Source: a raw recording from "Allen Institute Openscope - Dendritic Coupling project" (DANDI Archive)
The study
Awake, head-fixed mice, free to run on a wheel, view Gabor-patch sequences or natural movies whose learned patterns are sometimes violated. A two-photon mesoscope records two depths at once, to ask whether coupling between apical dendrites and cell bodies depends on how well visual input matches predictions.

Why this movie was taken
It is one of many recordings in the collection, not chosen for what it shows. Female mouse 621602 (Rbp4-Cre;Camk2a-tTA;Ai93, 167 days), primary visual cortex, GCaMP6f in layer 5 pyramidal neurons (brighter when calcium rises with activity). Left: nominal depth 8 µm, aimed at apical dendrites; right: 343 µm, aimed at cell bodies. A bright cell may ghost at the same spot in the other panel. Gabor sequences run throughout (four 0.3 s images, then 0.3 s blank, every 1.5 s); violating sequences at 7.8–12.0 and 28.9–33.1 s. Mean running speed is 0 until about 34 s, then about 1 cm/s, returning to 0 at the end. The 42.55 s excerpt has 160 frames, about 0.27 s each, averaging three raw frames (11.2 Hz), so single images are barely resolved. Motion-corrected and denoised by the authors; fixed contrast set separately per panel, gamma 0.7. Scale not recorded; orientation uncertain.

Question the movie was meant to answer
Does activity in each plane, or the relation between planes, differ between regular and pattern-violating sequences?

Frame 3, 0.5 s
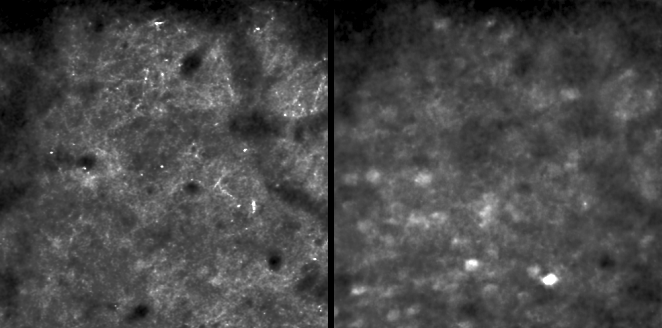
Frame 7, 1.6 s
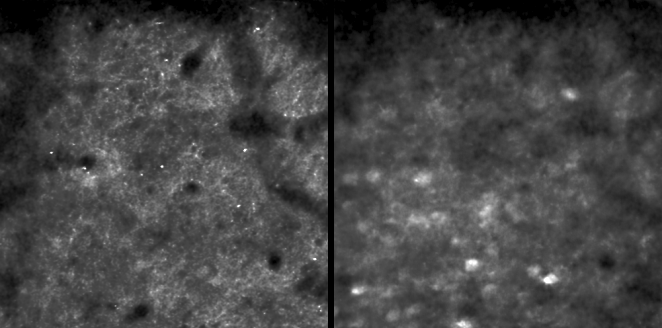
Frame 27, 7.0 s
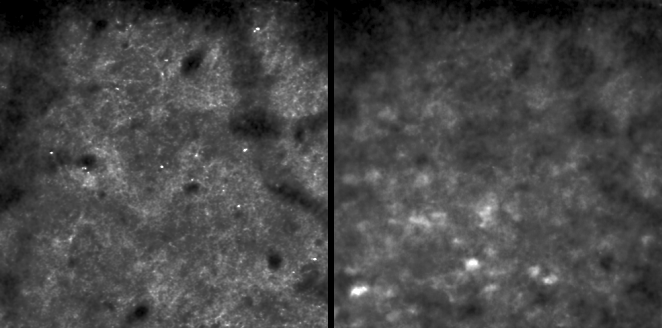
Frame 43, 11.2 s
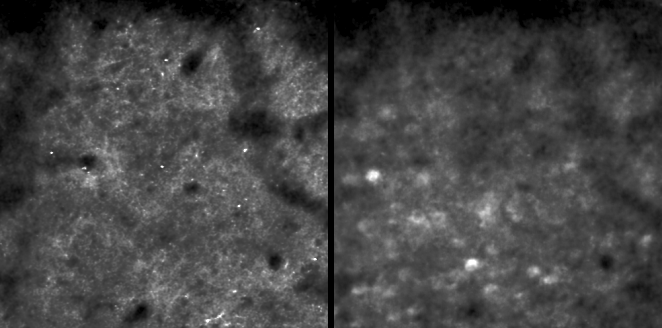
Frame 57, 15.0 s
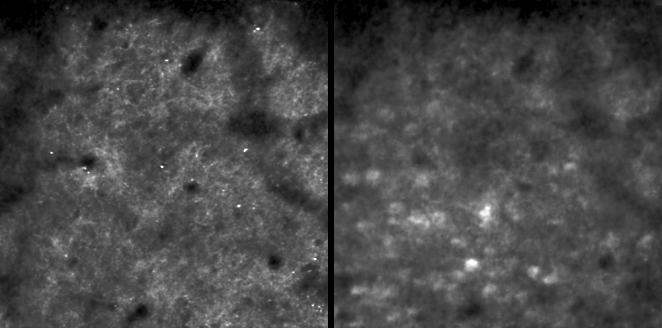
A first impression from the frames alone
Branch-wide tuft events seem to cluster just after the start of each 1.5 s Gabor sequence, while somatic flares look scattered. Seen: tuft events first appear at about 0.5, 11.0, 23.0, 35.1, 36.7, 39.6 and 41.2 s. Inference: if the violating blocks (7.8 and 28.9 s) begin at sequence onset and the cycle is about 1.5 s, all seven fall roughly 0.1-0.3 s into a cycle, around the first image. All three distinct fork onsets are among them. Exceptions are clear: 7.0, 12.0, 31.3, 32.9, 33.2, 33.7 s and the weak fork activity from 37.2 s. Several somatic onsets (10.4, 16.1, 21.1 s) fall late in the cycle. Most cycles evoke no visible tuft event, so this would be unreliable gating by the sequence start or by the preceding blank. The phase was worked out after the fact with frames of 0.27 s, so chance remains plausible.

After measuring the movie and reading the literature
Dendrite flashes not clearly timed to sequence start
In one mouse, brief flashes of dendrite branches near the brain surface are real, but their apparent clustering just after each 1.5-second picture sequence begins is not established in this 43-second clip (39 of 94 onsets in a window chosen afterwards), and the tuft planes of four other recordings did not show it on the same count.

The first reader saw dendrite branches flash near the brain surface and thought the flashes gathered just after each four-image Gabor sequence began, while cell bodies flared at any time. The decisive test, the whole raw session against the stimulus table, could not be run here.

The flashes are real: 54 detected events and no negative counterpart, with drift in that plane of at most 0.1 px. The fork lights at about 11.0, 23.3 and 39.6 s.

The timing is not established. The seven quoted times agree because they were picked from a longer list; with the reader's own exceptions the agreement vanishes (p 0.38), and none of 20 automatic settings reached 0.05 for a 1.5 s rhythm. Shuffling onsets within cycles gave p 0.15. Some measures go the other way. A window fixed after seeing the data holds 39 of 94 onsets, against 24% expected (p 0.020). Brightness-weighted rises give p 0.03, but p 0.43 without the two largest events. A 0.75 s rhythm, found post hoc, gives p 0.002 to 0.0095, though a scan over periods gives p 0.45 or 0.047. Somatic onsets are flat (47 frames), but the planes do not differ significantly (p 0.06 to 0.18).

In four other Gabor movies, none of the four tuft planes shows an excess in that window. One, rec_15985048, does lock to the sequence in its tuft plane, with a scan peak at 1.49 s, so the method can find locking. Its onsets prefer about 0.9 s, near the fourth image; only if bouts are merged do their starts fall early. Its deep plane also looks locked, but not after overlapping pixels are removed (p 0.18), whereas the tuft plane stays locked (p 0.014). Running begins near the Gabor onset there, and only the first half is significant alone.

Within this movie, tuft activity rises and falls with deep-plane activity at zero lag (r 0.56 after removing overlapping pixels, 0 of 149 shifts), also without the opening event. That bouts reflect brain state is inference. It agrees with published work in which V1 layer 5 tuft signals are widespread and coupled to the soma (PMC6974354). Sequence-aligned averages for dendrites and somata in the same design are already plotted, by caption, in PMC10860604; only a phase histogram of discrete events would be new.

Averaging three frames blurs onsets by 0.27 s, and a short excerpt can make such a cluster by chance. Locking of 30% would be missed about two times in three, so weak gating remains possible but unproven.

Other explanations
(1) Weak, unreliable locking of tufts to an early image after the blank: about 25%. For: 39 of 94 onsets in window (p=0.020), 10 of 18 episodes (p=0.035), early bout starts in rec_15985048 by one measure. Against: failed first-harmonic tests; 0 of 4 other tuft planes on the window count. Power: 50% locking would be detected 67-75% of the time, 30% locking only 30-37%.
(2) Two preferred phases 0.75 s apart: about 8%. For: jitter p=0.002-0.0095 and interval-shuffle p=0.004 in this movie; some grouped settings elsewhere (p=0.004 in rec_15984212, 0.023 in rec_15983810, 0.009-0.015 in rec_15985048). Against: period found post hoc; period-scan p=0.45 ungrouped, 0.047 grouped; 0 of 4 other tuft planes ungrouped (p 0.13-0.87); no stimulus element has that period.
(3) Drift or ghosting as the source of tuft events: about 2%. Left-plane drift at most 0.1 px, branch shapes, no negative counterparts. Crosstalk does contaminate the deep panel (27% of its active pixels overlap tuft footprints).
(4) Wrong sequence start: unlikely; violation blocks of 4.2, 2.7 and 5.7 s equal n x 1.5 - 0.3 s, fitting A onset to U offset (inference). Rayleigh tests do not depend on it.
PROCESSING: three-frame averaging blurs onsets by 0.27 s and leaves phase uncertain by about 0.13 s; it cannot create events but can weaken a real lock. Authors' denoising was not testable and could spread or share timing among segments. A 43 s excerpt of a roughly 65-minute session could produce the cluster by chance, and the opening event lies at its edge.

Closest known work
Nearest: PMC10860604 (opened, passages): same A-B-C-D-G / U design, separate L2/3 and L5 somatic and distal apical planes. Its Fig. 2A caption plots mean dF/F across the sequence for ROIs, so sequence-aligned dendrite and soma averages exist; the passages read show no phase histogram of discrete tuft events. Left as new would be only that event-phase histogram, which this clip cannot establish.
PMC10192216 (opened, passages): its data descriptor; 1.5 s sequence, somatic and dendritic ROIs show clear stimulus responses (Figs 5, 9 by caption). No event phase in what was read.
PMC6974354 (opened, passages): V1 L5 tuft signals are widespread, correlated, coupled to soma; vision and locomotion raise activity without changing coupling. Fits the co-activity here; different stimulus, single-neuron imaging, no sequence phase.
PMC10849505 (abstract only): V1 L2/3 imaging in sequence learning; not tufts.

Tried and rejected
A z-scored frame-difference detector was dropped: 313 positive, 320 negative calls. A first run on other movies printed nothing (filters too strict); replaced by noise-scaled thresholds. Neuropil median by phase bin: no clear effect in either plane.
Merging onset frames in dense movies was set aside because it keeps only bout starts and its null ignores the minimum spacing; it gives the early phase in rec_15985048, which counts against my reading.
My draft read rec_15985048 as locked in both planes. Checked and narrowed: superficial onsets not overlapping deep activity stay locked (266 of 326 events kept, R=0.31, p=0.014), but deep onsets not overlapping superficial activity do not (89 of 210 kept, R=0.13, p=0.18). Its second half alone is not significant (p 0.10-0.26).
Other deep-plane results against flat somata: rec_15983810 window 47/155, p=0.031, and 0.75 s p=0.039; rec_15984212 R=0.17, p=0.053. Those detections have many negatives (44 of 156; 25 of 123). No correction for multiple tests was applied.

